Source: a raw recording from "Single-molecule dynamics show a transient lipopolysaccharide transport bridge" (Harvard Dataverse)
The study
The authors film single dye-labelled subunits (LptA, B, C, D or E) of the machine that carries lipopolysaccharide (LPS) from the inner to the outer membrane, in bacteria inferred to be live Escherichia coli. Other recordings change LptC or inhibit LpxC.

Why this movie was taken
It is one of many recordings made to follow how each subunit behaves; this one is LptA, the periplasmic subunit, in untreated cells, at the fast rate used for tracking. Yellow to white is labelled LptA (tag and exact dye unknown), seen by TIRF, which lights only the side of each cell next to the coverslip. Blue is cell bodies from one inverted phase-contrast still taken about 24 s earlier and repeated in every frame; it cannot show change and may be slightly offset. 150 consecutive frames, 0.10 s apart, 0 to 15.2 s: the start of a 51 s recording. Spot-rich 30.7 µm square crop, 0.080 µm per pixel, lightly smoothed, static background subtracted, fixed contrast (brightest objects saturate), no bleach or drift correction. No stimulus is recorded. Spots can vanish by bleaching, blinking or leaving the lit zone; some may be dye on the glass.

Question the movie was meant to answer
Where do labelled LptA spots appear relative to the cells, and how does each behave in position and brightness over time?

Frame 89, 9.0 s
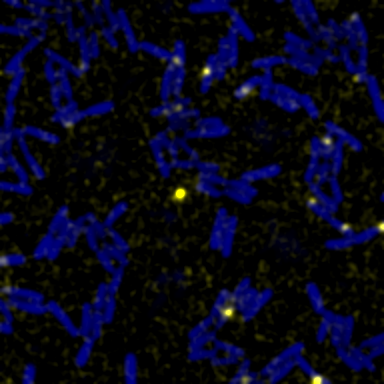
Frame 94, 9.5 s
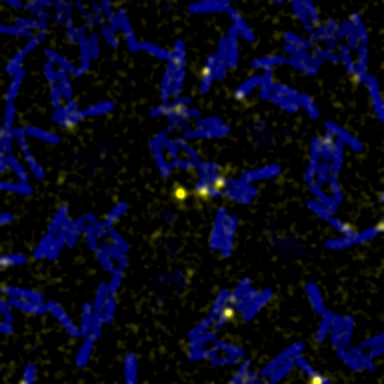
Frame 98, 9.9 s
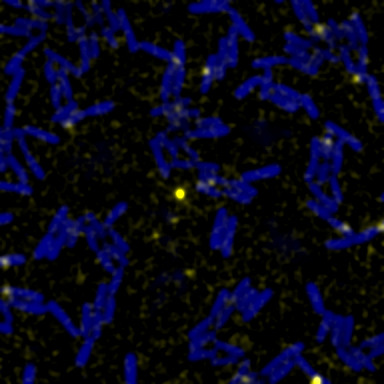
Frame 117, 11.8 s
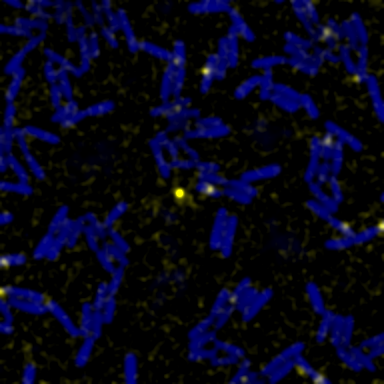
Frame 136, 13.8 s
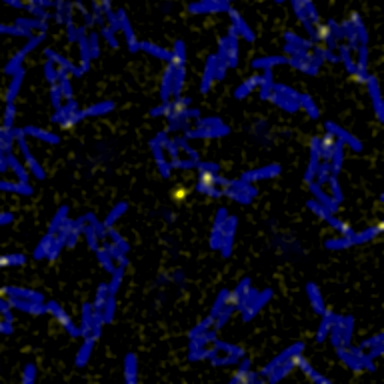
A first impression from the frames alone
After its 9 s hold ends, LptA signal returns farther along what looks like the same cell. Seen: the fixed spot spreads along the cell at 9.1 s and is absent at 9.9 s. An elongated signal then shows part-way along the rod at 12.5 s, and a compact one at nearly the same mid-cell place at 14.3 and 14.7 s, by eye about 1.5 µm from the old site. The neighbouring fixed spot near the rod's other end stays throughout. Inference: renewed signal on that cell supports the tether letting go while the dye stayed alive, followed by roaming and recapture elsewhere. The notes describe the loss but not this sequel. A different molecule, or one on an overlapping neighbour, would look the same.

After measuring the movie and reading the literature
After a long-held spot ends, signal wanders nearby
In one bacterium, a labelled LPS-bridge protein sat still at a cell end for 9 seconds, vanished, and was followed by wandering flashes and a 0.3-second stop near the other end of the rod; a second labelled molecule probably explains this, since such sequels are no commoner after holds end than before.

The tests that matter came out against, or cannot be run. Over 55 on-cell hold-ends in four LptA movies, a new multi-frame stop nearby followed in 20 and preceded in 24. Identity across the 2 s dark gap cannot be tested, and the rest of the 51 s recording is not supplied.

LptA is thought to complete the bridge that carries lipopolysaccharide between two membranes. If a bridge comes apart, its LptA should be free to wander and perhaps dock again. The first reader suspected one such episode.

What is seen, in one rod: a spot at the upper-left tip stays within about 40 nm for frames 1-89 and fades over 90-91. At frame 90 a compact spot lies 0.8 µm down the rod. The rod is then nearly dark for 2 s, while neighbour and background stay steady. Signal returns at frame 112 near the old tip, then at 123-128 and 141, and stops for 0.3 s at 145-147, 1.73 µm from the old site. Off-cell regions almost never give such peaks.

Three details change the story. The first return is at the old tip. The last stop is not mid-cell: the outline narrows 0.2-0.3 µm away, so it is probably a cell end or septum. And other signal was on the rod at frames 57-58 and 76 while the tip spot was lit, frame 76 being 0.28 µm from the later stop. That partly meets the reader's first refutation: 3/89 frames before and 10/60 after (p=0.007, clumped), but bursts only 2 and 4 (p=0.18).

A second mobile LptA, usually blurred from sight, explains this without recapture. Frame 90 has 1.98 times the held light, like frames 57 and 76 with two spots; yet only 1.36-1.42 times later single-spot frames, so this is not decisive. Against the second molecule, earlier spots are dimmer than most later ones, and the displacement coincides with the loss (p=0.04, in a case picked by eye). Against one molecule throughout, the stop's brightness is matched by only 2 of 87 held windows.

I put a different molecule, wholly or partly, at about 65%, the same one at 28% and a neighbouring cell at 6%. Whether the tip spot unbound or bleached is untested. Displaced signal at hold-ends is at chance (2 of 55), but added artificial spots were often missed, so release is not shown to be rare.

Mobile and immobile envelope proteins are known in live E. coli (PBP1A, PMC5078992; FtsN, PMC9525312). The source could not be opened; its title already says the bridge is transient. What is left is one ambiguous LptA sequel. Sparser labelling and full recordings of single-dye cells would decide.

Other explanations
(a) Same molecule let go, roamed and was briefly recaptured: about 28%. For: displaced spot 0.8 µm away as the hold fails; positions stay on one rod with possible steps of 0.1-1.0 µm. Against: 2 s of darkness; pre-loss signals at the same place; the stop is 1.33 times the held mean, matched by only 2 of 87 held 3-frame windows (2.3%), which disfavours one unchanged molecule but depends on depth; no excess over 55 hold-ends. (b) The held dye bleached as another molecule passed: part of the best explanation; needs a coincidence of about 4%. (c) Neighbouring cell: about 6%. The V-shaped neighbour's ridge is about 0.9 µm away and the best phase-to-fluorescence shift only 2-3 px, but that match is weak (r 0.147 against 0.128 unshifted), and the constriction leaves open which sister owns the stop. (d) Noise, drift, focus or splicing: <1%; background 4.2-4.8 and neighbour steady. (e) Blinking in place: cannot give positions 0.5-1.7 µm away.

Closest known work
Nearest opened: PMC5078992 (opened in part): TIRF single-molecule imaging of PBP1A/1B in live E. coli; mobile and immobile populations, with simulated switching between fast and slow states, and fast molecules ending tracks by leaving the field. Same kind of experiment and caveat; different envelope protein. PMC9525312 (opened in part): single FtsN-Halo molecules in E. coli switch between speeds and stationary periods, and a release-and-rebind model is proposed; different protein, at the septum. PMC10842706 (source; tried, not available): same protein and data; contents unchecked. PMC11458178 (opened in part): cites the source as Törk et al. 2023; spectroscopy, no cell tracking. PMC8727689 (opened in part): bulk LptA stability. PMC11940910 (search abstract only): B. subtilis PBPs in slow and fast states. PMC13742822 (short record opened, no match) and PMC12738788 (opened in part): Lpt structures. Left as new: one ambiguous LptA sequel; nothing established.

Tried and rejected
Displaced signal at hold-end: no excess (2 of 52; 2 of 55). Artificial spots of held brightness added to this test were detected 10-74% of the time by movie and 67.5% in this case, so it is a weak test that cannot show release is rare. New stops after against before: no excess. Before/after rate on this rod: significant by frames, not bursts. Brightness and total light as identity tests: undecided, with points both ways. Fits: frame 89 two-Gaussian degenerate and discarded; frame 57 single fit failed, replaced. One script crashed. NOT POSSIBLE: kymograph to 51 s (150 frames supplied); proving identity of a dye across 2 s of darkness; counting dyes per cell by bleaching to the end. Excerpting and processing: no time averaging, projection or splicing was seen to make the sequel. Smoothing and 2x enlargement widen spots but cannot create separate ones; clipped subtraction hides dim mobile signal, so 'dark' frames may not be empty; the TIRF zone hides depth; the one old phase still cannot show division or cell movement; the 15 s cut hides what followed. The case was picked by eye, so its p=0.04 is optimistic.

